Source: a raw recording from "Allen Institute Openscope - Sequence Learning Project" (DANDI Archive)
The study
Head-fixed mice on a wheel passively watch three 2 s natural movie clips (A, B, C) during two-photon imaging of four visual cortical areas. Random-order sessions come before and after training with repeated A-B-C, to ask whether neurons come to predict a learned sequence.

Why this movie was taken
One of many recordings, not chosen for its content and possibly uneventful. Awake female mouse 677038, 116 days old (Cux2-CreERT2;Camk2a-tTA;Ai93), random-order session after three training sessions, 20 min in. V1, 173 µm deep; GCaMP6f in upper-layer excitatory neurons brightens when a cell fires. Left: fluorescence. Right: dF/F against each pixel's clip median, 0 to +39%; flickering speckle is noise. Four raw frames averaged per frame, about 0.42 s apart, 0 to 59.26 s; 1.17 µm pixels; motion-corrected by the authors, smoothed, no bleaching correction. Onsets (s): C -1.2; B 0.8, 2.8; C 4.8; grey 6.8; C 8.8, 10.8, 12.8; B 14.8, 16.8; grey 18.8; B 20.8; C 22.8, 24.8; grey 26.8; A 28.8, 30.8; C 32.8; A 34.8; grey 36.8; A 38.8; C 40.8; A 42.8; C 44.8, 46.8; B 48.8; grey 50.8, 52.8, 54.8; A 56.8; grey 58.8. Mean running 5 cm/s at 6-9 s, 1 at 12-18 s, otherwise 0.

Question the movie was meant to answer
Does V1 fluorescence change over the clip, where and when, and is any change related to the clips, grey screen or running?

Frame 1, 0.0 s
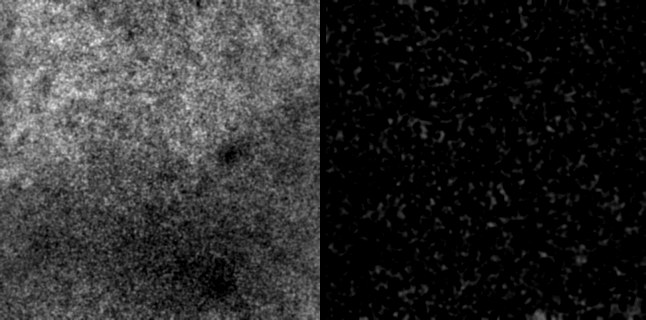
This patch of primary visual cortex holds layer 2/3 pyramidal neurons that express GCaMP6f. Visual input from the thalamus and neighbouring cortical cells drives them to spike, spikes open voltage-gated calcium channels, and calcium entering the cell makes the indicator brighten. In other V1 recordings GCaMP6f signals halved within about 0.15 to 0.35 s after a response peak (PMC4177405), so at 0.42 s per frame a short burst should glow for only one or two frames. In this mouse line, isolated single spikes are mostly missed under population-imaging conditions (PMC8060029). Upper-layer V1 cells are known to fire sparsely and selectively to natural scenes, and running often raises their gain. The coming minute mixes clips, grey screens and one short run, so it can test whether activity follows any of these.

At this moment the mouse is still and clip C has been playing for 1.2 s, yet no neuron is clearly active: dF/F shows only scattered speckle, apart from a weak patch at the field's edge that is too faint to call a response. Individual somata do not stand out from the diffuse glow, probably mostly neuropil and resting indicator. The small dark spot is probably a blood vessel cut across, and the broad dimmer region may lie under surface vessels or reflect uneven expression or illumination.

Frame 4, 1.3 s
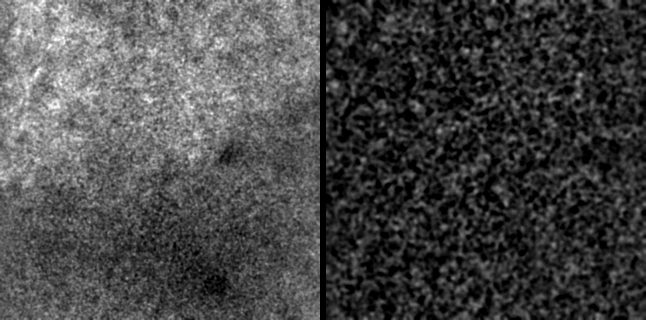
The whole patch of layer 2/3 brightens together at 1.3 s, about half a second after clip C gave way to clip B. The added signal is about equal in the brightest and the dimmest tissue, although resting fluorescence is about 1.5 times higher in the bright part. Pooled calcium in axons and dendrites should scale more with the indicator each region holds, so screen light reaching the detector is the likelier source, with neuropil a possible smaller part. The mouse is still, so running does not explain it. A thin, dendrite-like process shows in the raw fluorescence with no matching dF/F signal, so it is probably a steadily labelled process and not an active one.

Just before, at 0.8 s, two compact, roughly soma-sized spots glow, one of them already faintly at 0.4 s, and both largely vanish by the next frame. They are probably two neurons firing briefly as C ends, because GCaMP6f can lose most of a small transient within one frame. One transition cannot establish a response to B; later onsets must repeat it.

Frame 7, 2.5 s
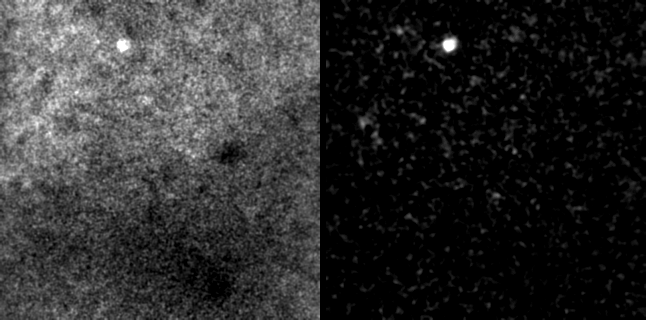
A single neuron now fires strongly. Its compact, roughly soma-sized glow is absent at 1.7 s, reaches the top of the dF/F scale by 2.1 s and is only slightly smaller at 2.5 s. So fast and local a rise fits a burst of spikes loading one pyramidal cell with calcium, while most neighbours stay dark, as sparse layer 2/3 coding would predict. It starts about 1.3 s into clip B with the mouse still, so a feature within the clip may have driven it, but spontaneous firing is equally possible until B repeats at 2.8 s.

Other spots, probably different cells or processes, flash more briefly: one near the field's edge at 1.7 s, and an elongated one at 2.1 s that has nearly faded by 2.5 s. Glows this short are what few spikes should give, as calcium is cleared and GCaMP6f decays within a few hundred milliseconds.

The field-wide rise has reversed while B still plays, so it was no sustained response to B.

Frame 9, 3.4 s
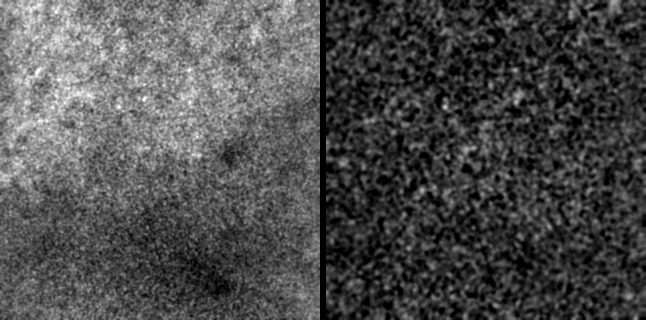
The patch of layer 2/3 brightens as a whole again at 3.4 s, about 0.6 s into the second clip B, after staying low at 2.9 s. The first B gave a similar rise at nearly the same delay, again with the mouse still, so it is probably locked to the clip. It again adds a similar amount of signal in dim tissue as in bright, somewhat more in bright, which suits light from a bright scene reaching the detector, with some pooled neuropil calcium perhaps on top. No soma clearly rises above this background.

The strongly glowing neuron is gone by 2.9 s, falling from about 30% dF/F into the noise within one frame. That fits a short burst that ended soon after 2.5 s, followed by fast calcium clearance and GCaMP6f decay; the tissue around it keeps its texture, so nothing shows that the cell moved out of focus. Its rise came 1.3 s into the first B, so the matching moment in this B, around 4.1 s, is still to come.

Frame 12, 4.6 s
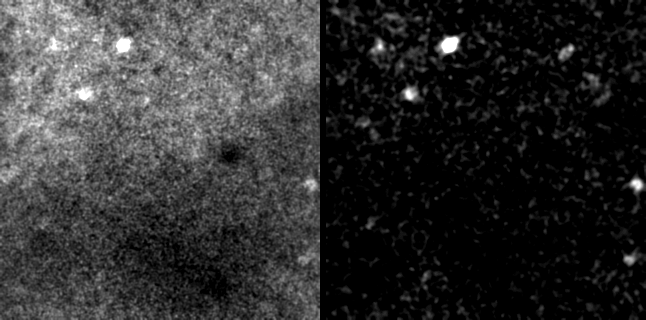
Three layer 2/3 neurons now repeat, at the same places and in the same order, the firing they showed in the first clip B. The one near the field's edge lights up at 3.8 s, about 1.0 s into B, weakens by 4.2 s and is gone by 4.6 s. The strongest cell and the elongated one follow at 4.2 s, 1.4 s into B, against 1.3 s in the first presentation. A repeat this exact in place and timing, with the mouse still, makes drive by B's scenes through the visual inputs much likelier than spontaneous firing.

At least two further cells join at 4.2 s that were silent in the first B, so part of the group varies between repeats. The strongest stays bright at 4.6 s as the elongated one fades and further spots appear. Separate rises and decays at fixed places fit calcium loading in individual cells, not one movement of the tissue. Faint streaks beside the strongest soma at 4.2 s may be its dendrites.

The field-wide glow also falls by 4.6 s, again late in B. Stimulus light could do that, but not ignite these isolated cells.

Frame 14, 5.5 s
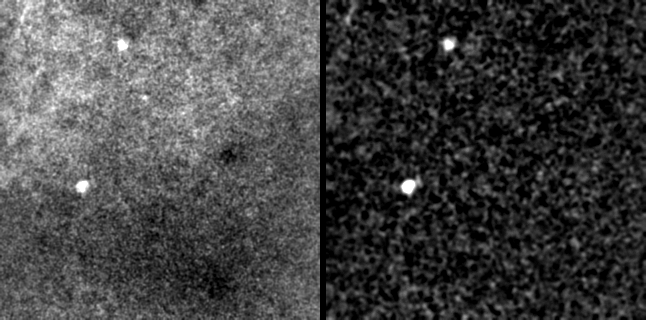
The layer 2/3 population changes its active members as clip B gives way to clip C at 4.8 s. Most cells that fired late in B fade by 5.0 s and are gone by 5.5 s, while the strongest has shrunk by 5.0 s but still glows 0.9 s after its peak, as expected if GCaMP6f is slowly releasing calcium after a large burst, perhaps topped up by further spikes. Another neuron, faint at 5.0 s, saturates the dF/F scale by 5.5 s, about 0.7 s into C, with a short side process that may be a dendrite. A third cell glows only at 5.0 s. The mouse is still, so C may be recruiting these cells, but C must repeat at 8.8 s to show it.

The field-wide level also rises by 5.0 s, within about 0.2 s of C, and stays up. It is therefore not specific to B, and so fast, uniform a step suits stimulus light at least as well as neuropil calcium.

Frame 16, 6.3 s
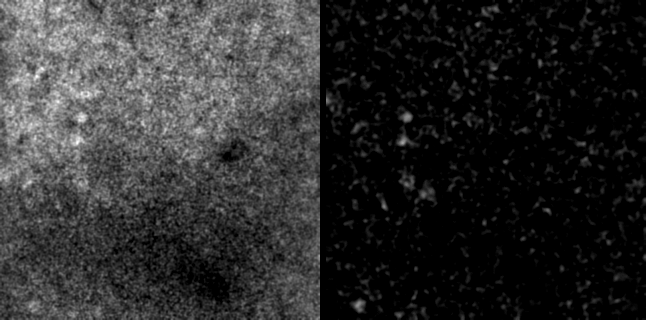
The cell that glowed late in clip B completes its decline, reaching a weak glow by 5.9 s and baseline by 6.3 s. A fall over more than a second is about what GCaMP6f should show after a large burst that ends with a few late spikes. The neuron that fired early in C behaves differently: it still saturates dF/F at 5.9 s, then drops to about 10% at 6.3 s. So steep a fall is possible for GCaMP6f when spiking stops abruptly. The run falls within 6 to 9 s, but the vessel-like dark spot and the tissue texture do not measurably change here, so a focus shift has no clear support.

Another neuron begins to glow at 6.3 s, among a few weaker spots, late in C and near the start of the run. One new cell cannot separate a response to C's ending from an effect of running. Other cells flash only at 5.9 s, far from these.

The field-wide level drops by 5.9 s, before the run and while C still plays. It was also low 1.2 s into the first C, which favours clip-locked modulation.

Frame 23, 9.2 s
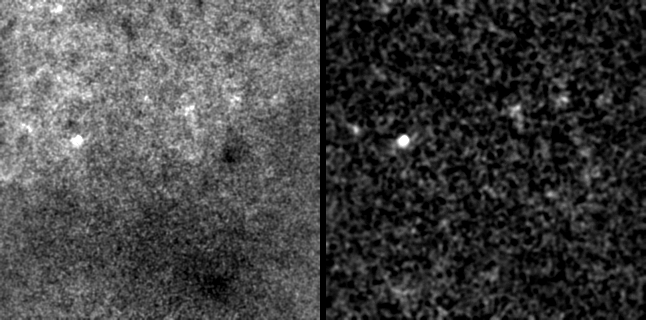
Individual layer 2/3 neurons keep firing late in the grey screen, so a burst does not need a movie clip. A strong cell and several weaker ones are already bright at 6.7 s, at the very end of clip C. The strong one weakens by 7.1 s as the neuron that began glowing at 6.3 s peaks, but all are nearly silent by 7.6 s, so this early group probably reflects the end of C. Two other cells then saturate dF/F at 8.4 s, 1.6 s into grey, probably spontaneously, through a response to the grey screen itself, or helped by the run. This handful is no larger than the group active late in B before the run, and a quiet moment separates the bouts, so running has not added a lasting gain increase.

The neuron that peaked at 7.1 s glows again at 8.8 s at the same place and saturates by 9.2 s, with a faint side streak that may be dendrite. The 8.8 s frame begins as C does, so C's opening may have driven it, but spikes from the end of grey are not excluded.

The field-wide level stays low through most of the grey despite running, then rises by 9.2 s, repeating the early rise in C. That ties it to the clip and not the run, and its equal size in dim and bright tissue favours screen light.

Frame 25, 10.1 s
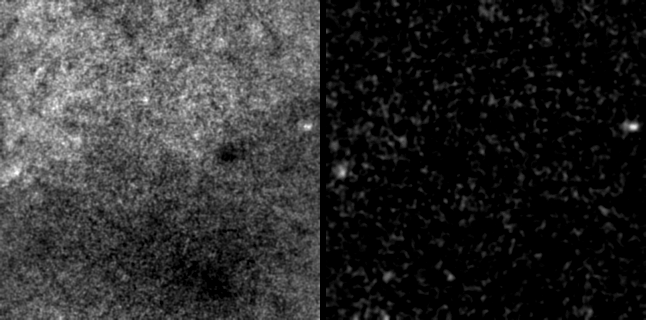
The layer 2/3 neuron that saturated dF/F early in clip C fades, to about half by 9.7 s and a third by 10.1 s. Half lost in one 0.42 s frame is an ordinary GCaMP6f decline, so its spiking has probably slowed or stopped while calcium is pumped out. It looks almost dark at 9.7 s partly because the whole field is brighter. The vessel-like dark spot does not measurably change, so there is no need to suppose that the cell moved out of focus as the run ended.

No cell saturates at 9.7 s, the match for about 5.7 s in the previous C, when a different neuron did. That weakens the idea that C reliably recruits that neuron. By 10.1 s one cell at the field's edge glows strongly, 1.3 s into C, and another weakly.

The field-wide level stays up at 9.7 s and falls by 10.1 s, 1.3 s into C. It was already down 1.1 to 1.2 s into both earlier C presentations, so its timing follows the clip, as screen light reaching the detector would.

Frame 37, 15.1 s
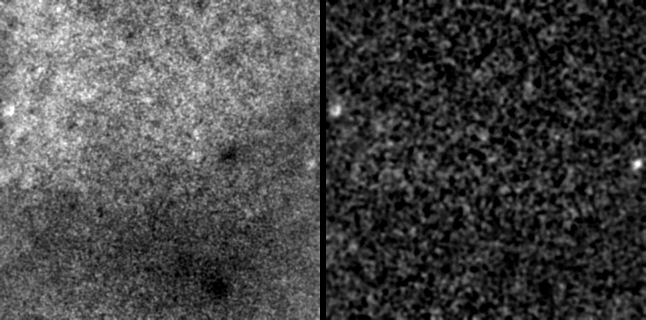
One layer 2/3 neuron keeps returning at the same place: it is the cell that glowed at 6.3 to 7.1 s and again at 8.8 to 9.2 s. It is already bright at 10.5 s, late in clip C, saturates dF/F by 10.9 s as C restarts, fades by 11.8 s, glows again from 12.2 s through the next C onset, saturates at 13.4 s and is weak at 14.3 s. Its bouts cluster around the ends and beginnings of C, so C's late or early scenes may drive it. However, it has been active only since the run began, so raised arousal or intrinsic bursting could also set it going.

Other cells repeat too. The strong cell of 6.7 s, near the end of C, glows again at 10.5 to 10.9 s at the end of the next C but one; a second cell glows late in two successive Cs, weakly at 12.2 to 12.6 s and strongly at 14.3 s. Several strong cells appear only once, so responses vary between repeats. As B begins, two edge cells glow at 15.1 s, one of them already at 14.7 s.

The field-wide level is low late in C and higher by 0.6 s into the third C and 0.3 s into B. Late in C the bright tissue stays nearer its usual level than the dim tissue does, so some neuropil calcium probably persists there on top of the screen-light change. Slow running brings no obvious population boost.

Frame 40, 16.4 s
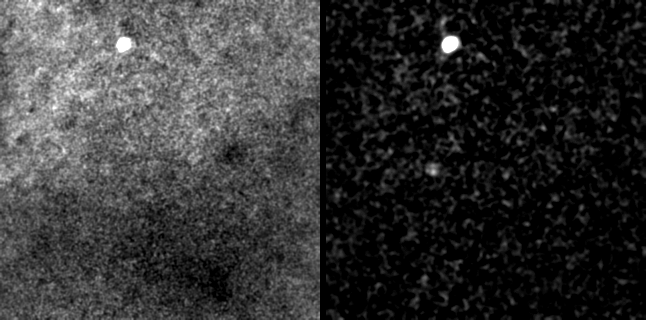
The layer 2/3 neuron that dominated both earlier clip Bs fires again late in B, after a moment when no cell stands out at 15.6 s. It is undetectable then, saturates dF/F by 16.0 s, 1.2 s into B, and is as bright or slightly larger at 16.4 s. It glows in the same place as at 2.1 and 4.2 s, 1.3 and 1.4 s into those Bs, so a scene near the middle of B probably drives this one cell each time. The burst has loaded its soma with calcium strongly enough to be equally obvious in raw fluorescence, and a faint extension beside it may be dendrite. A second cell, which glowed strongly at 12.6 to 13.0 s, glows weakly at 16.4 s.

The two edge cells are gone by 15.6 s, within one frame, as expected when a small calcium load clears; one was ring-shaped, as expected of a soma whose nucleus excludes GCaMP6f.

The field-wide level is high at 15.6 s and low by 16.4 s, repeating B's earlier course. Screen light explains that best, with a neuropil contribution not excluded, and slow running does not explain it.

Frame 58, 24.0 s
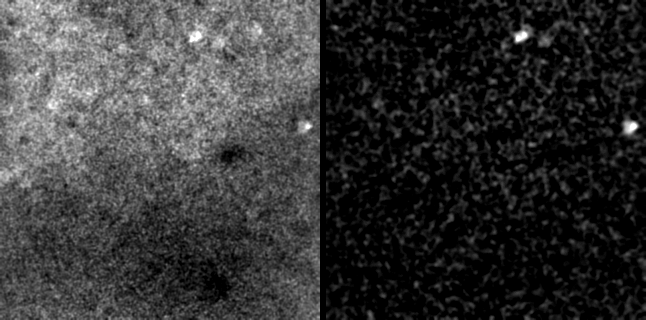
One layer 2/3 neuron is now firing in every clip B so far, five out of five. It is still bright at 16.8 s from the previous burst, goes dark by 17.7 s, saturates dF/F again at 18.1 and 18.5 s, and saturates once more at 22.3 s, 1.3 and 1.5 s after the two B onsets. Its dimmer glow at 18.9 and 22.7 s is the decay of those bursts as GCaMP6f loses calcium. It is silent early in B at 21.4 s and in grey at 20.2 s. A scene in the second half of B therefore drives it reliably through its visual inputs. What follows B differs each time (B, grey, C) and the mouse is still by 22.3 s, so neither the next stimulus nor running explains it.

Other cells share part of this. One glows at the end of three successive Bs, at 16.8, 18.9 and 22.7 s, and the weak cell of 16.4 s returns at 22.7 s.

By 24.0 s, 1.2 s into C, two other cells glow strongly. The one at the field's edge is the cell that fired at 10.1 s, 1.3 s into an earlier C, which suggests tuning to a middle scene of C.

The field-wide rise recurs early in B and is absent at 20.2 s in grey.

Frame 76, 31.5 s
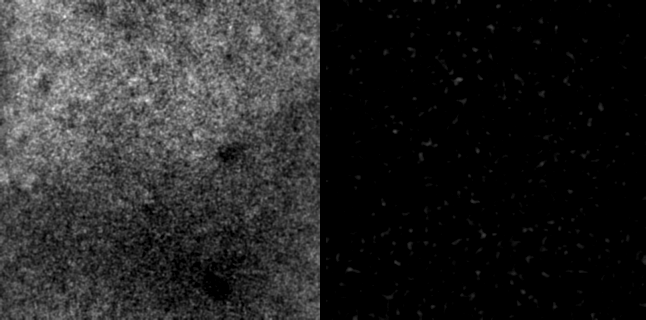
Several layer 2/3 neurons repeat their timing as clip C plays twice. The field-edge cell that glowed 1.2 s into the first C glows again at 26.1 s, 1.3 s into the second, and so, weakly, does the other bright cell of 24.0 s. Two further cells glow late in both, at 24.4 and 26.5 s, and another edge cell at the end of both, at 24.8 and 26.9 s. This chain of cells, each at its own moment, fits successive scenes of C driving differently tuned neurons.

Grey silences them by 27.3 s. Then two neurons fire at 28.2 to 28.6 s, 1.4 s into grey; they are the pair that fired 1.6 s into the grey at 8.4 s. A delayed response to the grey screen would explain this, but so would spontaneous co-activation.

As the first A begins, one neuron saturates dF/F at 29.0 s, with a slightly ring-like soma, and is still bright at 29.4 s. It is the cell that fired early in C at 5.5 s. No cell stands out at 31.5 s, 0.7 s into the second A.

The field-wide level is high at 29.0 s but lower 0.7 and 1.5 s into A than in mid-grey. With the mouse still, a screen darker than grey in those scenes explains this better than neuropil calcium.

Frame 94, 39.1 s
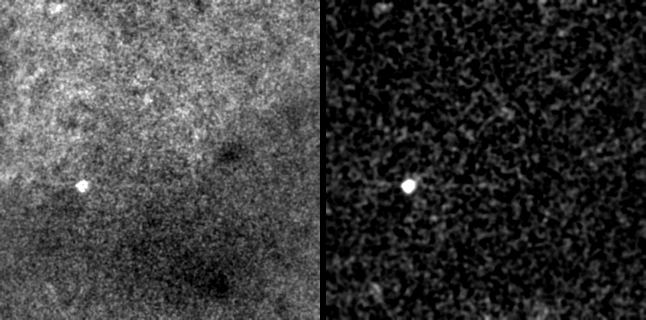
One layer 2/3 neuron fires strongly early in clip A in three of four presentations. Having fired at 29.0 s, it fires again from 34.9 to 35.3 s and at 39.1 s, always within about half a second of A's onset and in the same place. It is undetectable late in A and in grey at 37.8 s. C preceded one of these As and grey the other two, and the mouse is still, so A's opening is the likelier drive. However, it stayed dark 0.3 and 0.7 s into the A that began at 30.8 s, so it responds unreliably. It also fired early in one C at 5.5 s, so it favours A but does not belong to it alone.

A different group fires about 1.1 to 1.3 s into A. Three cells glow together at 31.9 s, and the same three glow again at 36.1 s, joined by one at the field's edge. A middle scene of A probably drives them, after the opening has driven the first neuron.

The field-wide level is high 0.3 s into A, intermediate at 0.5 s and low later, as changing screen brightness within A could produce. It is low again 1.2 s into C.

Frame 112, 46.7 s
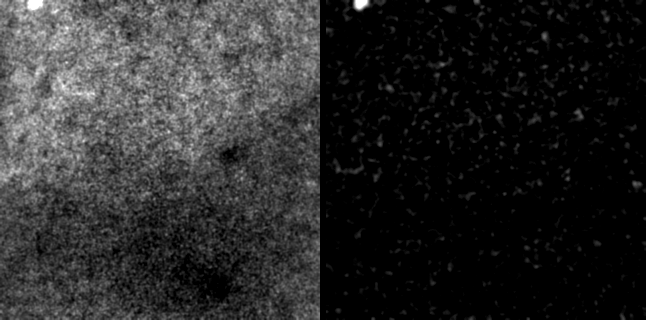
The layer 2/3 neuron that favours clip A's opening fires again, for the fourth time in five As. It is silent through 42.5 s, glows weakly at 42.9 s as A starts, saturates dF/F at 43.3 s, 0.5 s into A, and is gone by 43.7 s. The weak first frame begins at A's onset, so it fits the start of the response.

A's middle scenes also recruit recurring cells. One that glowed at 31.9 and 36.1 s glows again at 39.9 s, 1.1 s into A, and at 44.1 s, 1.3 s into the next, when a second member of that group joins it. Both are dark at 40.3 s, so their responses last only a frame or so and vary in strength.

C has its own set. The edge cell that marks C's end glows at 42.9 s, the mid-C edge cell returns weakly at 45.8 to 46.2 s, and at 46.7 s, 1.9 s into C, a third edge cell saturates dF/F, as it glowed late in three earlier Cs. It precedes the next C onset, so that onset did not trigger it.

The field-wide level is high 0.6 to 0.8 s into C and at A's onset, and low late in both. So prompt a rise in A favours screen light over slower neuropil calcium, and stillness rules out running.

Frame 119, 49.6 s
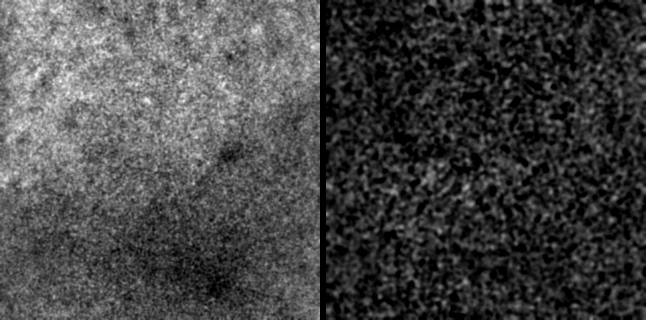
One layer 2/3 neuron at the field's edge fires late in clip C yet again. It saturates dF/F 1.9 s into one C, leaves almost nothing 0.4 s later as C restarts, and glows again in the same place at 48.3 and 48.8 s, as the second C ends. It also glowed late in C at 24.4, 26.5 and 34.5 s. C, A or B has followed these moments and the mouse is still, so drive from C's final scenes is the likeliest explanation. The last glows are weaker, perhaps from fewer spikes. The fall within a frame is steep but within what GCaMP6f shows elsewhere here when a cell stops spiking, and the tissue does not visibly move.

A second edge cell repeats as well: it glows at 47.9 s, 1.1 s into C, the same phase as at 10.1, 24.0, 26.1 and, weakly, 46.2 s. Together the two mark the middle and end of C. One or two other spots at 47.9 s and another at 48.8 s are less repeatable. None stands out early in B.

The field-wide level is again high early in C and B and low late in C. The early rise adds about as much signal to dim tissue as to bright, which favours screen light over neuropil.

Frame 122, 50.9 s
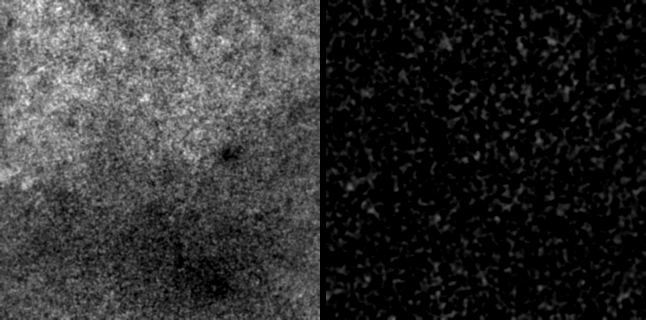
The layer 2/3 neuron that marks late clip B fires again, its sixth response in six Bs. Undetectable at 49.6 s, its soma is near the top of the dF/F scale by 50.0 s, 1.2 s into B, and stays bright at 50.4 s, clearly in raw fluorescence too. It sits in the same place as in every earlier B and rises at the same delay of 1.2 to 1.5 s, now after 26 s without B. B's middle scenes therefore drive it reliably. This burst is smaller, at about 30% dF/F against about 45% in most earlier Bs, so it probably fired fewer spikes. The mouse is still, and the rise precedes grey. A second spot at 50.4 s is barely above noise.

By 50.9 s, 0.1 s into grey, only a faint trace remains in its place, as it did after the first B; a smaller calcium load that stops being topped up should fade this fast. The simultaneous field-wide drop may also push residual calcium signal below the display floor.

The field-wide level is still up at 50.0 s, then falls at 50.4 s, before grey, repeating B's usual course.

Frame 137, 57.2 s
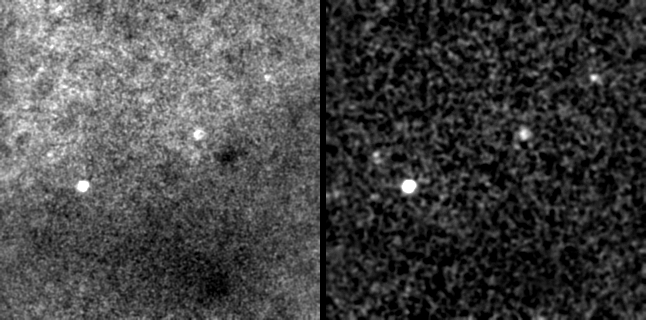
The layer 2/3 neurons stay almost silent through most of the long grey screen, then resume firing before clip A. No soma stands out clearly from 50.9 to 55.1 s, as expected when patterned visual drive is missing, though brief events could fall between samples. Then one edge neuron fires for about a second, bright at 55.5 and 55.9 s and strongest on the display at 56.3 s, when a second cell glows weakly. This edge neuron also fired in the grey screens at 8.4 and 28.2 s and in none of the clips at comparable strength. It may respond to the grey screen or fire when patterned input is absent, but it skipped four other grey screens, so spontaneous firing remains possible. Anticipation of A cannot be inferred in a random-order session.

By 57.2 s, 0.4 s into A, these cells are dark and the neuron that favours A's opening saturates dF/F, in the same place as in four earlier As. Another cell beside the vessel-like spot glows moderately, and two are weaker.

The field-wide level rises most in A, yet also fluctuates modestly during grey, which constant screen light cannot explain. In A, bright tissue gains more than dim tissue, so some neuropil calcium probably contributes.

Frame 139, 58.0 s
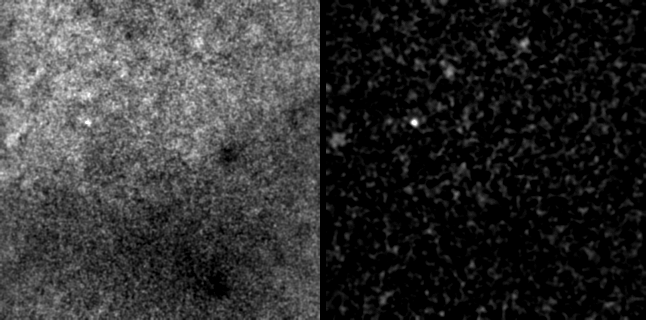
The layer 2/3 neurons that fired at the opening of clip A quieten as the clip continues, and the cells tuned to A's middle take over. The strongest cell dims by 57.6 s to an uneven, ring-like glow, as expected when calcium-bound GCaMP6f in the cytoplasm surrounds an indicator-poor nucleus, and it is gone by 58.0 s. That stepwise fall fits calcium clearance after a burst that has ended. The cell beside the vessel-like spot disappears within one frame, as a smaller calcium load should.

At 58.0 s, 1.2 s into A, three faint patches appear where cells glowed at 36.1 s, 1.3 s into an earlier A; one of them has now glowed at this phase in five of six As. Each patch is weak, but their shared place and timing make a clip response likely. A brighter compact source appears with them. It is smaller than the earlier soma, so it may be the edge of a cell body or a dendrite; it glowed weakly once before, late in A at 44.6 s.

The field-wide level falls by 57.6 s and stays low, repeating A's earlier course with the mouse still.

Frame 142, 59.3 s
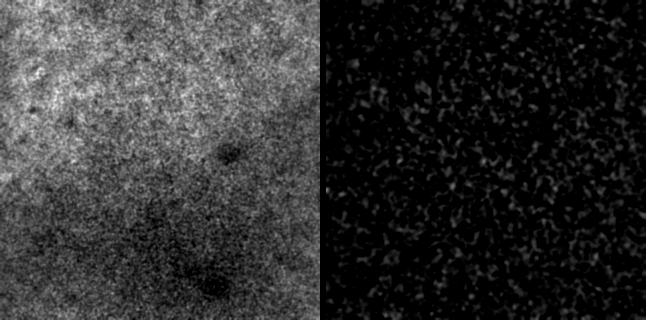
The layer 2/3 population falls quiet as clip A ends and grey returns. The compact source seen at 58.0 s is gone by 58.4 s, along with the weak mid-A cells, and no soma stands out through 59.3 s. A loss within 0.4 s fits few spikes and quick calcium clearance; the tissue texture and the vessel-like spot stay within their usual variation, so a change of focus is not needed.

The field-wide level is lowest late in A and climbs by 59.3 s, 0.5 s into grey, in dim tissue at least as much as in bright. A screen brighter than A's last scenes would do this, and the mouse is still.

Over the minute, sparse neurons fire in clips and grey. One neuron responded late in B in all six presentations and another early in A in five of six, with further cells recurring in mid-A and in mid- and late C, which is good evidence for clip drive. Firing was busiest from about 3 to 12 s, around the run but starting before it, and thinner afterwards. One random-order minute cannot show sequence prediction.

